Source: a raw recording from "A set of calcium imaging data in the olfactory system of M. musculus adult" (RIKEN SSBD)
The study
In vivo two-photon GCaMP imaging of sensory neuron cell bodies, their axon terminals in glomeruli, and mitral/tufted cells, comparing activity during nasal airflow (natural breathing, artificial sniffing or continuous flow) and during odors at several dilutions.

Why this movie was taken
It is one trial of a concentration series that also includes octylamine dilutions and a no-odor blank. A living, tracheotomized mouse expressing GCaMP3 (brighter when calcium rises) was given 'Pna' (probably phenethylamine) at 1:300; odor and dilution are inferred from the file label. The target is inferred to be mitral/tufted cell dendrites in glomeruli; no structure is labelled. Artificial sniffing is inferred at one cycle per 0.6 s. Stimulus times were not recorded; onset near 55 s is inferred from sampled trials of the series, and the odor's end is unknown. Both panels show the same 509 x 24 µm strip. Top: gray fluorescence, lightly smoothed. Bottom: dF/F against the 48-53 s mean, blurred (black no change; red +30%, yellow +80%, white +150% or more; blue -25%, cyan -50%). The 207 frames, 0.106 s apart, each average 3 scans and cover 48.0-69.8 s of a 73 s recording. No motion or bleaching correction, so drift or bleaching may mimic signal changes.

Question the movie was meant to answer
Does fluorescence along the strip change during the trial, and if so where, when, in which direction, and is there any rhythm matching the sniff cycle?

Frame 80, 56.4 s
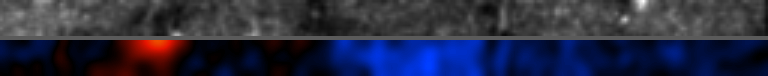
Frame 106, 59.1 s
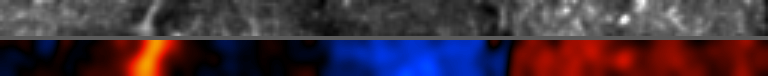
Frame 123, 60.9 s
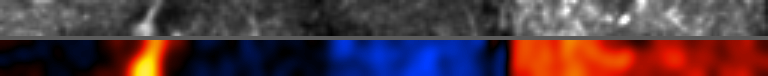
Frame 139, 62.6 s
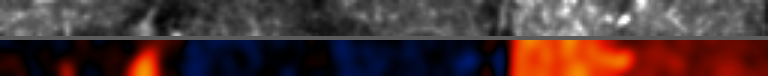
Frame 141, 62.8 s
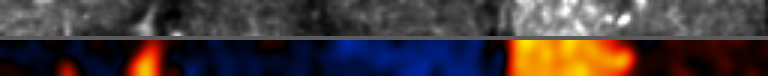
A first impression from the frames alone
A second, delayed recruitment stage occurs about 3 s after the first odor-period changes, at two distant sites. Seen: the first changes (suppressed block, diffuse spot at the first gap, weak rise beyond the bright spots) are present by 56.0-56.7 s. A second set begins later: the slanted process is sharply lit by 58.6 s, and the territory past the slender process switches from slightly low at 58.6 s to clearly raised at 59.1 s. Both sites remain bright past 61.5 s. Inference: two unconnected sites joining within about 1 s suggests a common cause, such as odor concentration crossing a threshold late, slow mucus uptake of an amine, or slow circuit disinhibition. The excited territory was weakly suppressed before its jump, so it may escape from inhibition rather than simply be a slow responder.

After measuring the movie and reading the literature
Two late responses, but not one shared event
In a mouse smelling an odor, two distant spots in the brain's smell centre lit up two and three seconds after the first response, but in the three comparison odor trials only one of them was late, so the two delays probably do not share one cause.

The decisive tests, a repeat of this odor and a trace of the odor itself, cannot be run on the available files. What follows rests on one mouse, one Pna trial, three octylamine trials and one blank.

When the odor arrived, the olfactory bulb did not respond all at once. Within about a second one block lost its sniff-locked activity and a diffuse spot at the first dark gap brightened. Later, two places about 240 µm apart joined in, as the first reader saw. The lower end of a slanted process began rising at 57.96 s. The territory beyond the slender process switched on at 59.02-59.13 s across its bins.

The two late events appear together in 1 of 4 odor trials. The slanted process is late in 4 of 4, following the fast spot by 2.12 s with Pna and 2.01, 2.12 and 2.23 s at rising octylamine dilution, and is silent in the blank. Its early signal is not above baseline in any of the four. The small rise with dilution goes the way a threshold model predicts, but a nine-fold change moves the lag by only about 0.2 s. Against another fast region it is 2.23 s at all three octylamine doses by the 10% criterion. A late threshold crossing is therefore unlikely to be the main cause. A circuit or intrinsic delay is untested, and so is the cell's identity. A second hump occurs in 4 of 4, but in one trial the preceding decline comes before the fast responses end, so I do not call it an off response.

The territory responds at once in 3 of 3 octylamine trials. With Pna it dips by about 19%, then climbs in sniff-locked steps and stays raised until about 69 s. The strongest octylamine dose opened shows a similar slow component (r 0.76, one pair). Slowly facilitating input is documented (PMC8059884). Escape from inhibition fits the order of events but is not shown. The blank shows modest changes here from about 55 s, so this site is not silent without odor.

Could processing have made this? Averaging three scans blurs time by 0.1 s, and the seconds-long lags survive different regions and background subtraction. The blurred colour panel was not used. The excerpt ends at 69.8 s, so late decays are cut. Indicator sensitivity could hide weak early firing.

Slow bulb responses are known: mitral cells and glomerular interneurons often peak seconds into a long odor (PMC4219419). What is left as new is the near-constant two-second lag of one structure. The source paper was not available to read.

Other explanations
1. Common late cause (odor crossing a threshold late at the nostril): the slant's lag changes by at most about 0.2 s over a nine-fold octylamine dilution and is the same for Pna, so a late threshold cannot be its main cause. About 10%, because the 0.1-0.2 s trend goes the predicted way and Pna was tested once.
2. Slow mucus uptake or release of an amine: not needed for the slant. Possible for the territory (slow rise, persistence to about 69 s), although other Pna changes start by 55.6-56.5 s. Pna's spot starts 0.63 s (one sniff) later than in Oca2700 at the same sniff phase, which fits slower arrival or later delivery. About 25% as a contributor to the territory delay.
3. Territory escapes from inhibition: the dip is seen (-0.19), but dip and later rise occupy the same pixels and both may scale with baseline brightness (r -0.83 between maps, 0.78 with baseline). Sequence alone cannot decide. About 30%.
4. Residual odor or valve effect: the blank shows block suppression (-0.24) and a territory rise (+0.35 at 57.2 s) from about 55-55.6 s. These sites are therefore not silent without odor, but nothing in the blank steps at 59 s. About 10%.
5. Slow or insensitive indicator: GCaMP3 may miss weak early firing, so the slant's true activity could begin before 2 s. Not testable; it would change the mechanism, not the recorded lag. About 15% as a contributor.
6. Drift, focus, processing or display: <3% for the events themselves.

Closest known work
- PMC4219419 (opened, passages read): nearest. With 15 s odors, mitral cells and glomerular-layer interneurons show slow-rise/slow-decay and increasing responses, only about 25% peaking within 3 s; tufted cells are fast; off responses occasional in mitral cells, rare in glomerular interneurons. Same: multi-second slow responses. Left as new: a roughly 2 s lag kept in 4 of 4 trials over two odor labels and three doses in one structure, followed by a second hump.
- PMC8059884 (opened, passages read): glutamate drive to M/T dendrites shows slow facilitating rises and prolonged decay, and higher concentration recruits slowly increasing responses in weakly responsive glomeruli. Nearest for the territory; little is left as new there.
- PMC3578271 (opened): juxtaglomerular ON and OFF cells, OFF proven by varying duration, which was not possible here.
- PMC6397951 (opened): juxtaglomerular onset latencies span about 150 ms; a 2 s lag lies outside that.
- PMC5890244 (opened): sister M/T cells differ in timing and dose dependence.
- PMC4672005 (opened): concentration shifts M/T latency by milliseconds.
- PMC8369031 (opened, only a reference-list passage returned): no relevant result.
- PMC6397952, PMC6597857, PMC8578712: abstracts only.

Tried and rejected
- Another trial of the series: not in the list, so no Pna repeat or second Pna dose.
- Drift and repeated frames: nothing found. The y-shift estimate is all zeros on this thin interpolated strip and is weak evidence; x shifts of 0.1-0.3 px were detected.
- Threshold dependence: within each criterion the slant lag varies by about 0.2 s between trials. The territory lag grows from 3.18 to 4.66 s with criterion because it ramps. At the 50% criterion and light smoothing Oca900's territory crosses 1.48 s after the spot, reflecting its slow second component.
- Right-hand region as the time reference for Pna: unusable, because it is itself weak and slow there (lag 0.2 to -1.2 s). The fast-reference check therefore covers octylamine only.
- Second hump as an odor-off response: not supported as such. In Oca8100 the slant peaks at 59.2 s and reaches its trough at 61.14 s, before the right-hand region's steepest fall at 61.67 s, so the decline cannot be caused by that fall.
- Travelling signal down the process: not shown; a fast diffuse signal overlapping a slow structure fits better (inference).
- Aligning the territory across trials: 3.35-3.85 s shifts, but the blank also gave r 0.88, so not used.

